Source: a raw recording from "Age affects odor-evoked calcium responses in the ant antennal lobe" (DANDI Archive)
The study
The authors image odour responses in the antennal lobe of living clonal raider ants (Ooceraea biroi) and ask whether odour coding differs between young, nurse-like ants (about two weeks old) and older, forager-like ants (about two months old). The collection covers five general odorants and two alarm pheromones at 3% or 48%, plus paraffin oil solvent.

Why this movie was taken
It is one recording of many, not chosen for what it shows. A 16-day-old worker (clonal line B; ie1-DsRed, ObirOrco-QF2, 15xQUAS-GCaMP6s) was given 48% 3-hexanone, a general odorant, triggered from 2.4 to 7.4 s. GCaMP6s reports calcium in olfactory sensory axons in the glomeruli. Right lobe; up is lateral, right is anterior, but the picture may be rotated or mirrored. Top row: mean of 4 planes 25-70 µm deep; bottom: 4 planes 85-130 µm deep. Left: fluorescence, contrast set separately per row. Right: dF/F against the first 3 volumes (dark grey no change, brighter a rise, black a fall). 40 volumes, 1.21 s apart, 0-47.18 s; 0.385 µm per pixel. Only 8 of 33 planes are used. Planes were aligned in x and y; depth motion and bleaching are uncorrected and can mimic changes.

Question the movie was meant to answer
Does calcium in the sensory axons change around the odour, and if so where, when and for how long?

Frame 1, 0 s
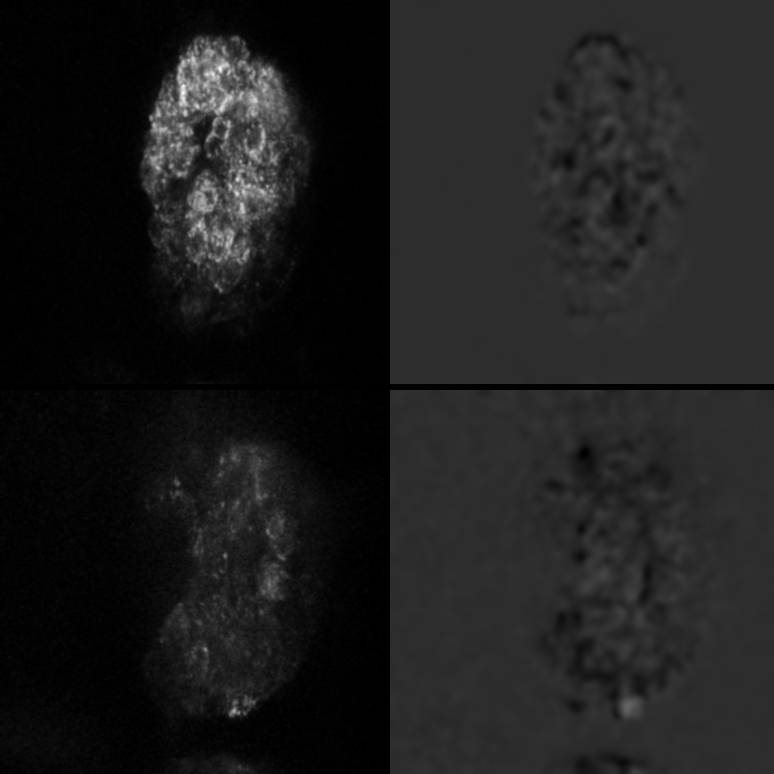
The antennal lobe is the ant's first olfactory relay, and here we see the input to it: axons of Orco-expressing sensory neurons arriving from the antenna. In insects, neurons sharing an odorant receptor generally converge on the same glomerulus, where they synapse onto projection neurons and local interneurons. Clonal raider ants have roughly 500 glomeruli. Odour binding opens receptor–Orco channels in the antenna, spikes travel to the terminals, and calcium enters to drive transmitter release; GCaMP6s reports that calcium, though slowly. The experiment asks which glomeruli 3-hexanone recruits in this young, presumably nurse-like worker, and for how long.

No odour has been triggered yet, so the axons are at rest. In the shallow planes their terminals form tightly packed glomeruli, several with bright rims around dimmer cores, as expected if sensory axons are densest at the periphery. This resting glow mixes reporter abundance with basal calcium, so it does not rank activity. Relative to baseline, the lobe shows only weak, patchy differences. One small cluster of terminals at the nominally medial edge of the deep planes stands above baseline. Since it precedes the odour, it may be spontaneous firing, or a slight depth shift; it cannot be an odour response.

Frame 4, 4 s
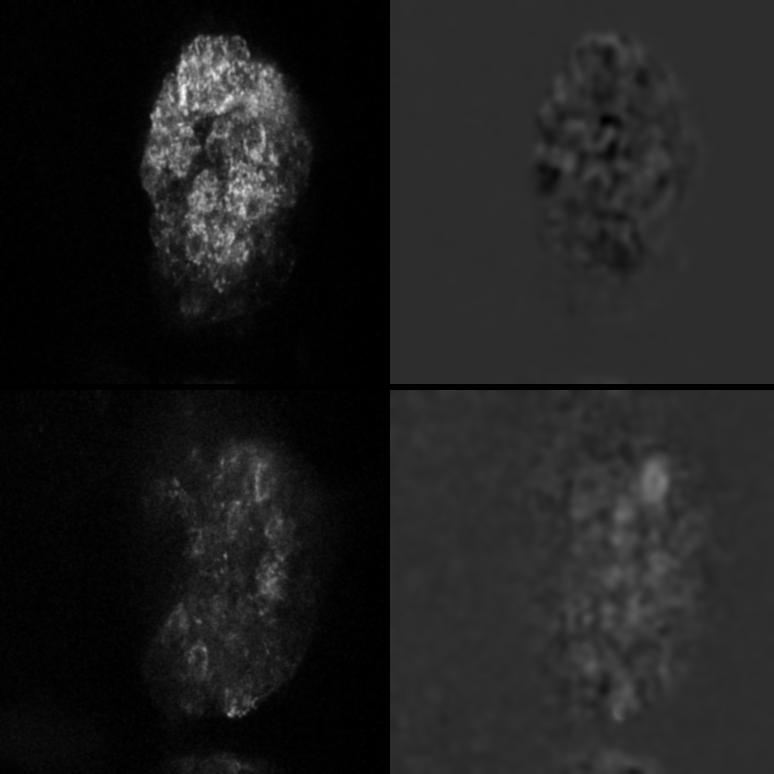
A small group of sensory axons has probably begun to respond: about a second after the odour trigger, one oval, glomerulus-sized patch near the lateral, nominally anterior edge of the deep planes stands about 35% above baseline. It had crept up by only about 10% in the last of the three baseline volumes, which itself began as the odour was triggered. If the patch is a single glomerulus, its axons likely share a receptor that 3-hexanone activates, with spikes opening presynaptic calcium channels. Odour travel time and GCaMP6s rise time would both delay the visible onset, so the calcium may still be climbing.

Weaker elevation spreads through the deep lobe, perhaps from less strongly driven axons, but tissue movement could also produce it. The shallow terminals show mixed rises and falls, and ring-like rims there faded by 2 s, suggesting a depth shift; no convincing response appears there. The medial cluster flagged earlier lost its elevation and dipped at 2 s, which favours movement over sustained firing. Whether the lateral patch persists in place will test it.

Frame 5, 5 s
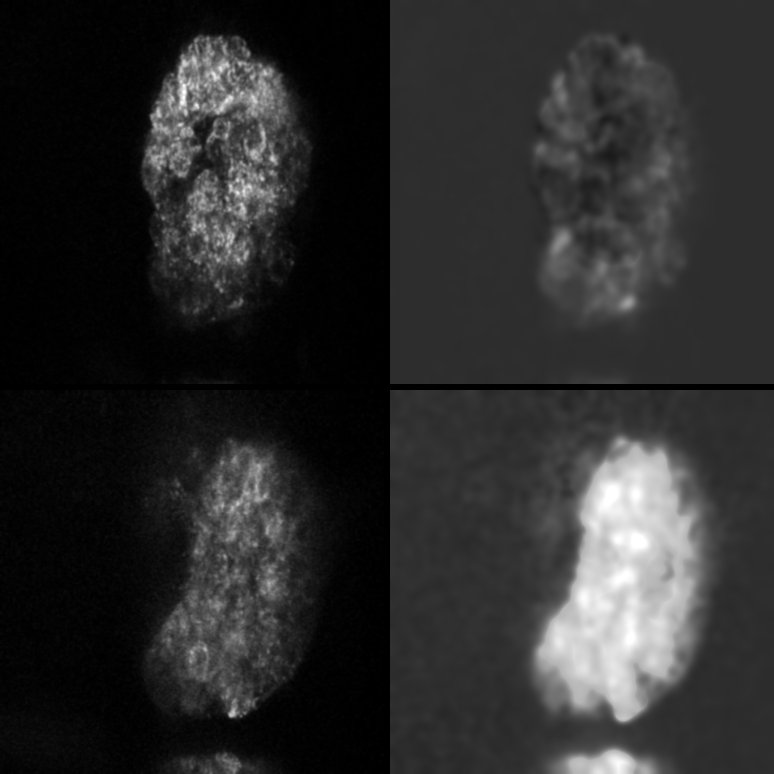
Calcium has now surged in sensory axons across most of the deep lobe, about 2.4 s after the trigger and within a single volume. The deep terminals brighten together, with several glomerulus-sized peaks on a high, continuous rise. The ring-shaped glomerulus and the bright medial tip stay in place, and faint fibres outside the posterior edge barely change, so a depth shift or illumination change is unlikely to explain most of this. At 48%, 3-hexanone probably drives many receptor types, although light scattered from strongly active glomeruli may fill the gaps between them.

Shallow axons rise only modestly, mainly in medial and marginal patches, so recruitment is strongly depth-dependent so far; sequential plane scanning could exaggerate this. Neuropil across the medial gap, probably the opposite lobe, also rises, consistent with odour reaching both antennae. The oval patch seen at 4 s is now engulfed and is not the strongest peak, so it may have been an early responder, but its isolation did not last.

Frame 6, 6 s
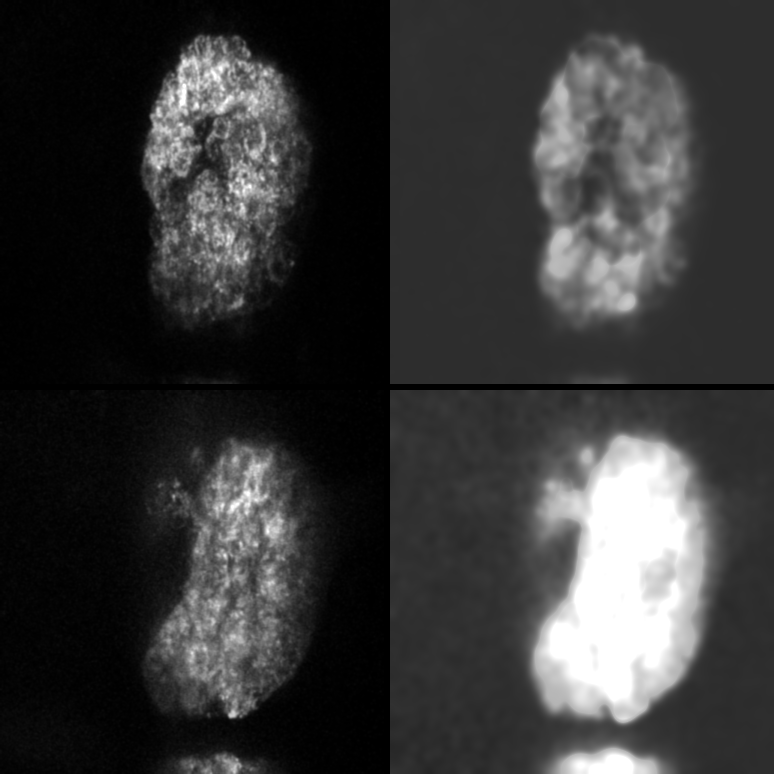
The response has reached the shallow sensory axons while the odour is still on, so the earlier depth difference was at least partly a difference in timing. Calcium rises in discrete, glomerulus-sized patches, strongest in the medial third and along the posterior margin. The two shallow spots that led at 5 s persist and strengthen, which supports real, receptor-specific recruitment. Axons around the central gap remain near baseline, so the shallow map is still selective. The lag could reflect less sensitive receptors crossing threshold as odour accumulates, slow GCaMP6s rise, or the order in which planes are scanned.

Deep terminals climb further, but dF/F now saturates the display and hides their ranking; one anterior patch stays weaker. The faint structures outside the posterior edge, which I used as an unresponsive reference, now rise clearly too; they are probably sensory axons or terminals recruited later, though a small depth shift could contribute. The opposite lobe also strengthens.

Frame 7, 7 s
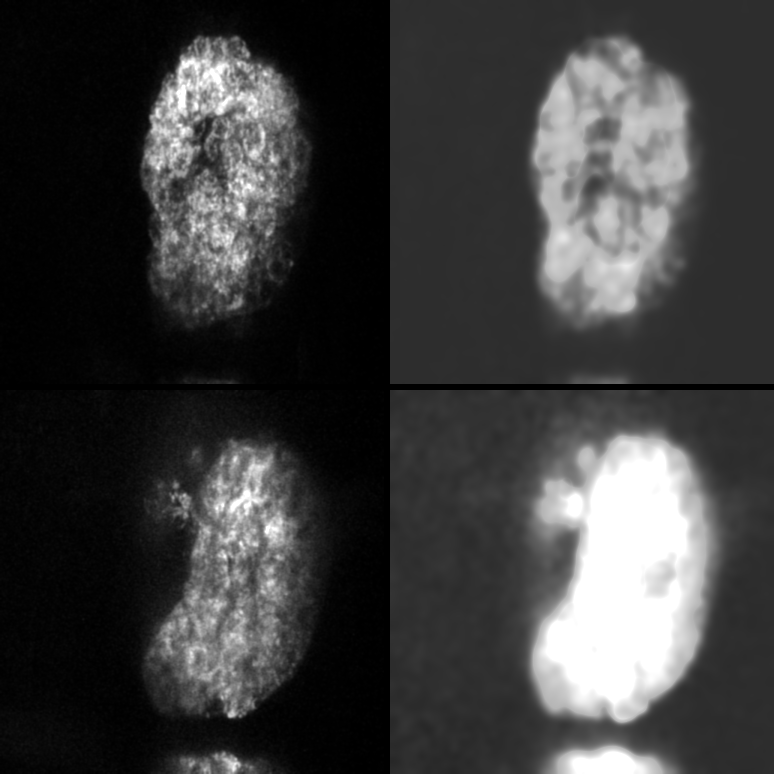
Sensory axons across most of the shallow lobe have now joined the response as the odour pulse nears its end, nearly 5 s after the trigger. The lateral and anterior glomeruli have caught up with the medial ones that led at 6 s, so part of the earlier shallow pattern reflected timing rather than which receptors respond at all. Many patches now reach a similar level, perhaps because of broad recruitment at 48%, with scattered light blurring differences.

The low spots in the central column partly overlie the axon-poor gap, so I should not have taken the quiet there at 6 s as good evidence of selectivity. Other low patches nearby, within axon-rich neuropil, are better candidates for weakly driven glomeruli.

In the deep lobe the weaker anterior patch persists in place, though smaller. In the small cluster beyond the posterior edge, the terminals nearest the lobe rise sharply, supporting late recruitment, although a depth shift remains possible. No decay is visible yet.

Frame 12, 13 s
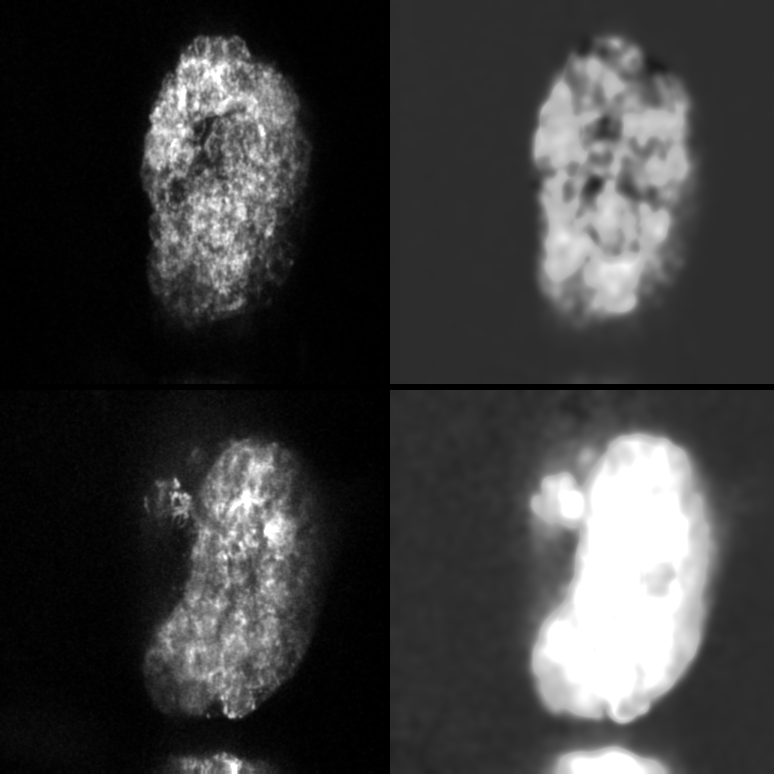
Sensory axons went on loading calcium for 2-3 s after the nominal end of the odour pulse and have only just begun to clear it. Average fluorescence peaked at about 1.9 times baseline in the shallow lobe near 8-10 s and at about 4.8 times in the deep lobe near 10-11 s; by 13 s both have slipped by several percent. The dF/F display is still saturated over most deep terminals and hides this turn, but the fluorescence itself is almost unclipped. GCaMP6s unbinds calcium slowly, but probably not slowly enough to explain this alone; 3-hexanone may linger around the antenna, or receptor neurons may keep firing. Prolonged calcium in Orco axons after an odour ends is known from flies [PMC5960692].

The shallow axons are diverging: large medial and posterior patches stay high, while the central low spots deepen and parts of the lateral margin slip below baseline from about 11 s. Some terminals may be clearing calcium sooner, perhaps because their receptors were weakly driven.

A gradual depth shift probably contributes, though. Paired edge losses favour it, and new strands have come into view in the cluster beyond the posterior edge, while a small neighbouring patch fades. I therefore trust that cluster's late recruitment less than I did at 7 s.

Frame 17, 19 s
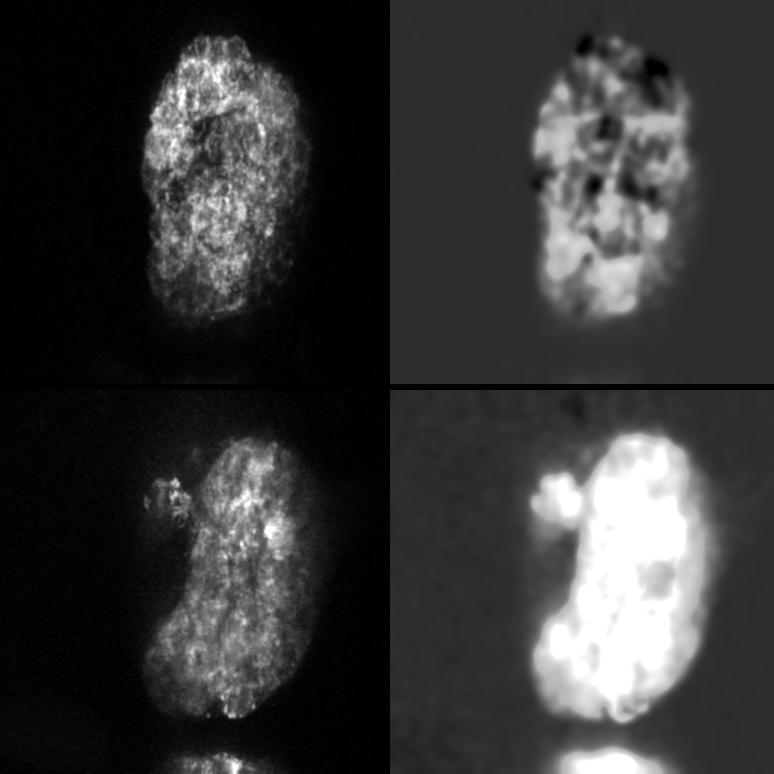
Sensory axons are now slowly clearing calcium, nearly 12 s after the nominal end of the odour pulse. Most deep terminals remain well above baseline, with about three quarters of the peak rise left on average, but the raised response has broken into glomerulus-sized peaks as the dF/F drops out of saturation at the lobe margins and in patches near the medial end. The weak anterior patch stays in place and widens as its neighbours fall, though its axons too remain at about twice their resting fluorescence. The decline is gradual, unlike the surge at 5 s, suggesting that the drive from the antenna wanes slowly; bleaching may add to it.

Shallow terminals decay unevenly and faster, keeping just over half of their average peak rise. Two large medial patches hold up best, while lateral and central areas sink. Stronger odour drive or slower calcium clearance could sustain them. Dark lateral corners deepen and a spot appears on the posterior margin; real suppression of resting activity is possible, but their edge positions favour a depth shift.

In the cluster beyond the posterior edge, the terminals nearest the lobe have dimmed by about a quarter since 13 s, but the farther strands have brightened slightly. Opposite changes in such close neighbours suggest that depth drift is mixed with decay there.

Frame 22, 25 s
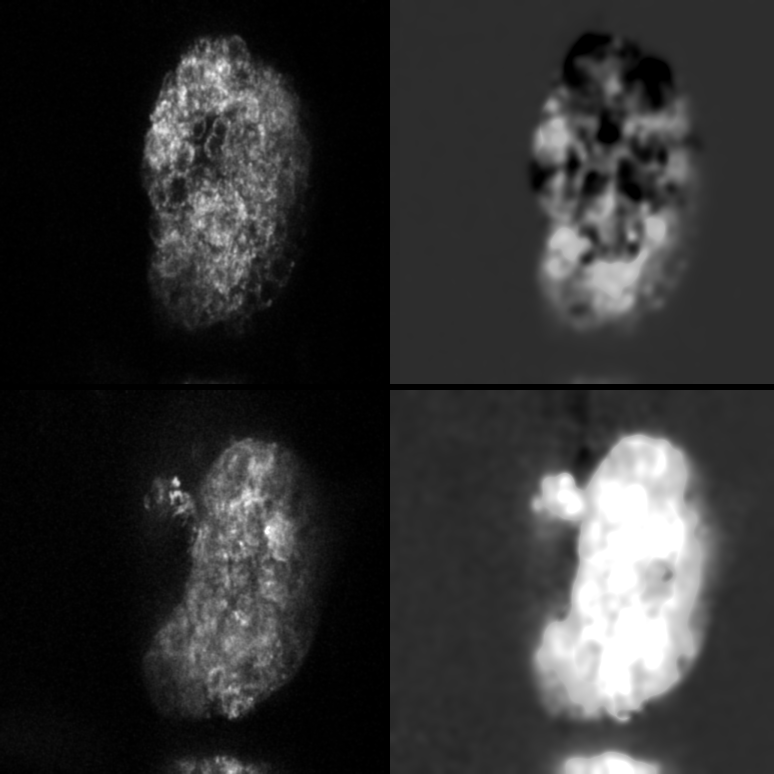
Sensory axons throughout most of the deep lobe still hold calcium well above baseline about 18 s after the nominal end of the pulse, and so does the probable opposite lobe. Through 24 s the decline is slow: deep glomeruli separate further as the lateral end and margins dim, and the weak anterior patch gains a darker core. Waning receptor drive and slow calcium clearance could both produce this.

The sharper change at 25 s is probably movement rather than physiology. Within one volume, ring-shaped glomerular outlines sharpen in the axon-poor central gap, where similar rings stood at 0-1 s and faded at 2 s, and others appear along the anteromedial margin, while the anterior bright glomerulus in the deep planes looks broader. Calcium decay would dim terminals in place, not bring outlines in and out of view, so the tissue likely shifted in depth, perhaps partly back toward its starting level.

The sudden darkening of the lateral cap and central column therefore should not be read as inhibition. The large medial patches stay elevated through the shift, making them the best evidence for a persisting shallow response.

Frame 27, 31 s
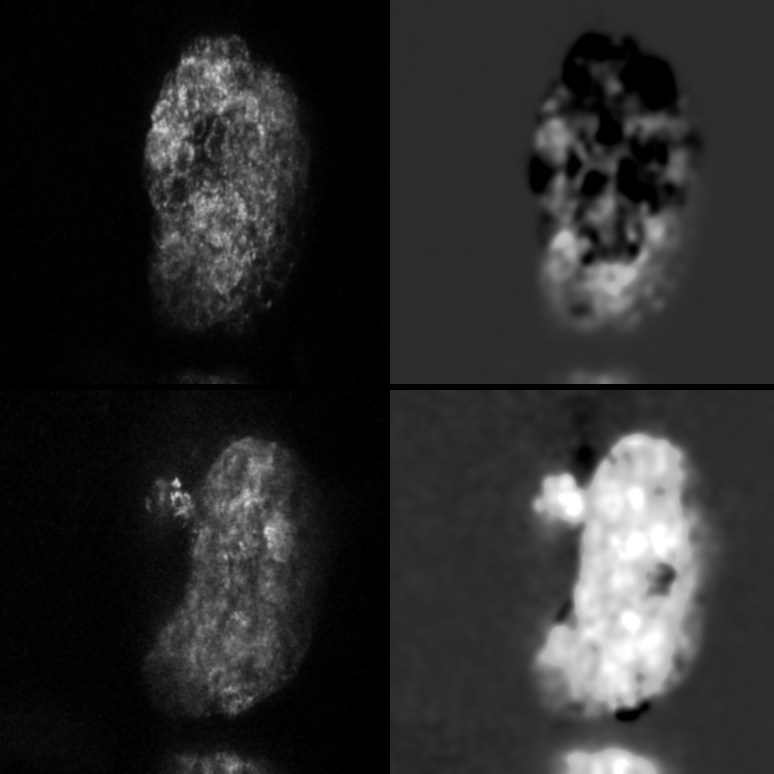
Calcium keeps draining slowly from the sensory axons, yet most deep terminals remain above baseline about 24 s after the nominal end of the pulse. The average deep rise reaches half of its peak only at about 30 s. Through 30 s, the broad deep signal resolves gradually into separate, glomerulus-sized peaks. These may mark axons with stronger drive or slower calcium clearance. The weak anterior patch darkens in place, its core now near or below baseline. The shallow medial patches also fade, but stay raised.

At 31 s the decline turns abrupt, probably because the tissue moved again. Deep signal drops by about a tenth within one volume, and dark crescents appear at the medial tip and posterior notch, where the bright tip and its ring fade. Meanwhile the opposite lobe becomes more visible in the shallow planes, unlike a uniform decay. I would not read this step as faster clearance or inhibition. The rings sharpened in the central gap at 25 s remain, so that shift has not reversed by now, and later shallow losses stay unreliable.

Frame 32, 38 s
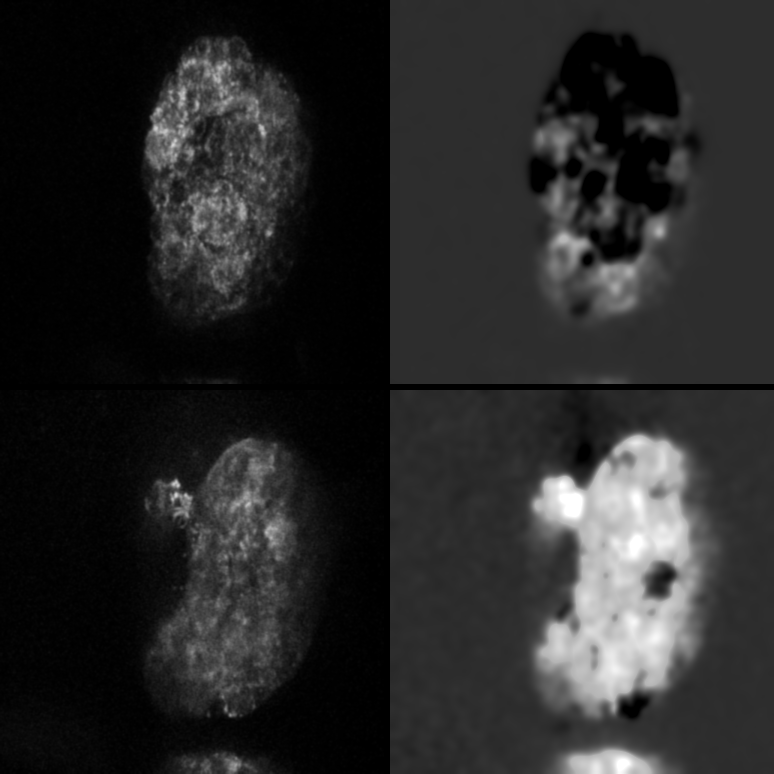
Deep sensory axons are still clearing calcium slowly, and most remain above baseline about 30 s after the nominal end of the pulse. The same glomerulus-sized peaks stay in place while the tissue between them dims, so this is probably a residual odour response, with bleaching perhaps adding to the decline. The weak anterior patch now falls below baseline. Its fluorescence had climbed to about 2.7 times rest by 11 s, so nothing suggests that it was silenced during the odour. Resting activity could be suppressed only now, but bleaching or slow depth drift is a simpler explanation where little response is left to mask them.

The abrupt drop at 31 s was mostly movement: by 33 s the dark medial and posterior edges had shrunk and the opposite lobe had faded from the shallow planes. The edges darken again from 35 s, as a rounded glomerular outline sharpens in the medial shallow lobe and the rings in the central gap fade. The shallow medial patches shrink and dim but stay above baseline; how much is calcium clearance is uncertain.

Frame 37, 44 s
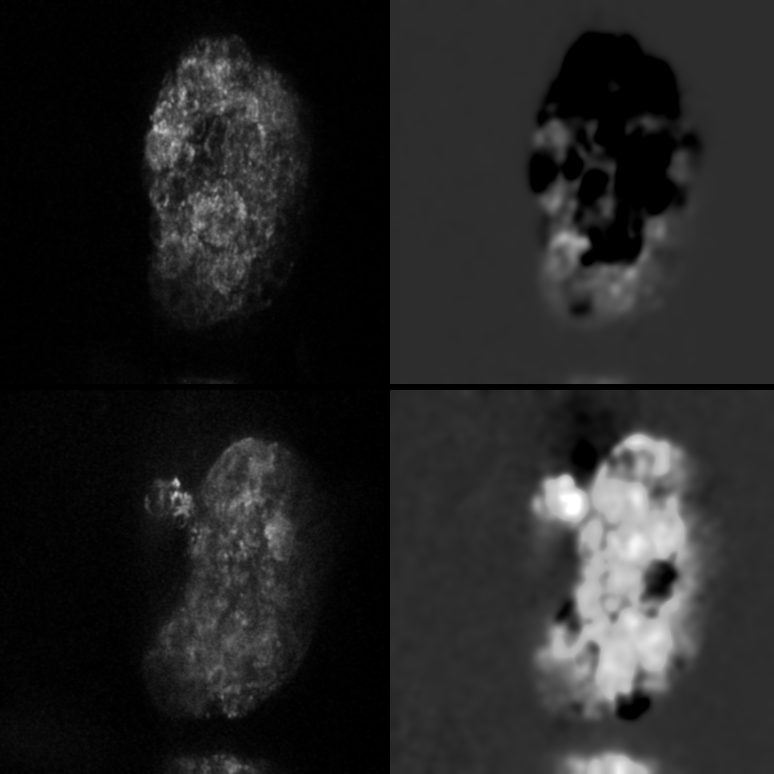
Sensory axons are still shedding calcium slowly, and about 36 s after the nominal end of the pulse most deep terminals have not returned to baseline. The residual signal now divides into rounded, glomerulus-sized units separated by narrow dim seams. Those seams probably mark glomerular borders, where axon terminals are sparse and much of the earlier signal was scattered light. Along the posterior side they sharpen within one volume at 40 s, so movement helped to expose them. The lateral end and posteromedial corner fall furthest; weaker drive, faster clearance or tissue drift could each explain that. The weak anterior patch stays dark and in place.

That step at 40 s is one of the largest changes in structure since the shift at 25 s: fine outlines return in the central gap, the rounded medial outline blurs, and both depths dim together, by about 6%. The tissue has therefore probably shifted in depth again. In the shallow lobe, the losses merge across the lateral cap and central column, while the medial patches dim but remain raised; the losses should not be read as inhibition. A dark spot also deepens just outside the posterior edge of the deep lobe, a reminder that loss of signal need not mean inhibited axons.

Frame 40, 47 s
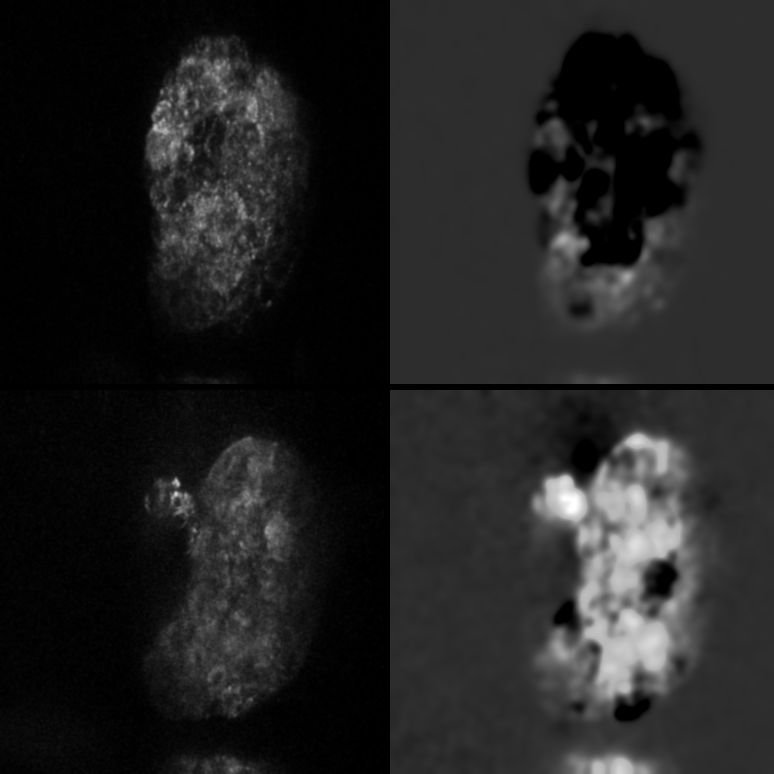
Sensory axons end the recording with calcium still raised in much of the deep lobe, almost 40 s after the nominal end of the pulse, so their full recovery was not captured. The deep average remains more than half above baseline, about 15% of its peak rise. Decay is uneven: over these 3 s the narrow strip of terminals along the posterior side breaks into small, dim-bordered units, while the larger medial and central groups hold up better. Those axons may have been driven more strongly or may clear calcium more slowly, but bleaching and drift leave this unsettled. The weak anterior patch stays dark without spreading. In another recording of this ant, given 48% 4-methyl-3-heptanol, the same place dimmed by about 40% without ever rising, so bleaching or drift probably explains most of its fall.

Shallow medial patches dim further and look more fragmented. At 47 s lateral glomerular outlines sharpen and small spots appear at the anteromedial margin, so another slight depth shift probably contributes.

Overall, 3-hexanone was followed by a rapid, broad deep rise, a smaller and slightly later shallow one, and slow decay. This recording alone cannot separate odour from airflow. In the 4-methyl-3-heptanol recording, however, one medial glomerulus brightened strongly while the rest of the lobe did not, so the breadth here probably reflects 3-hexanone itself.

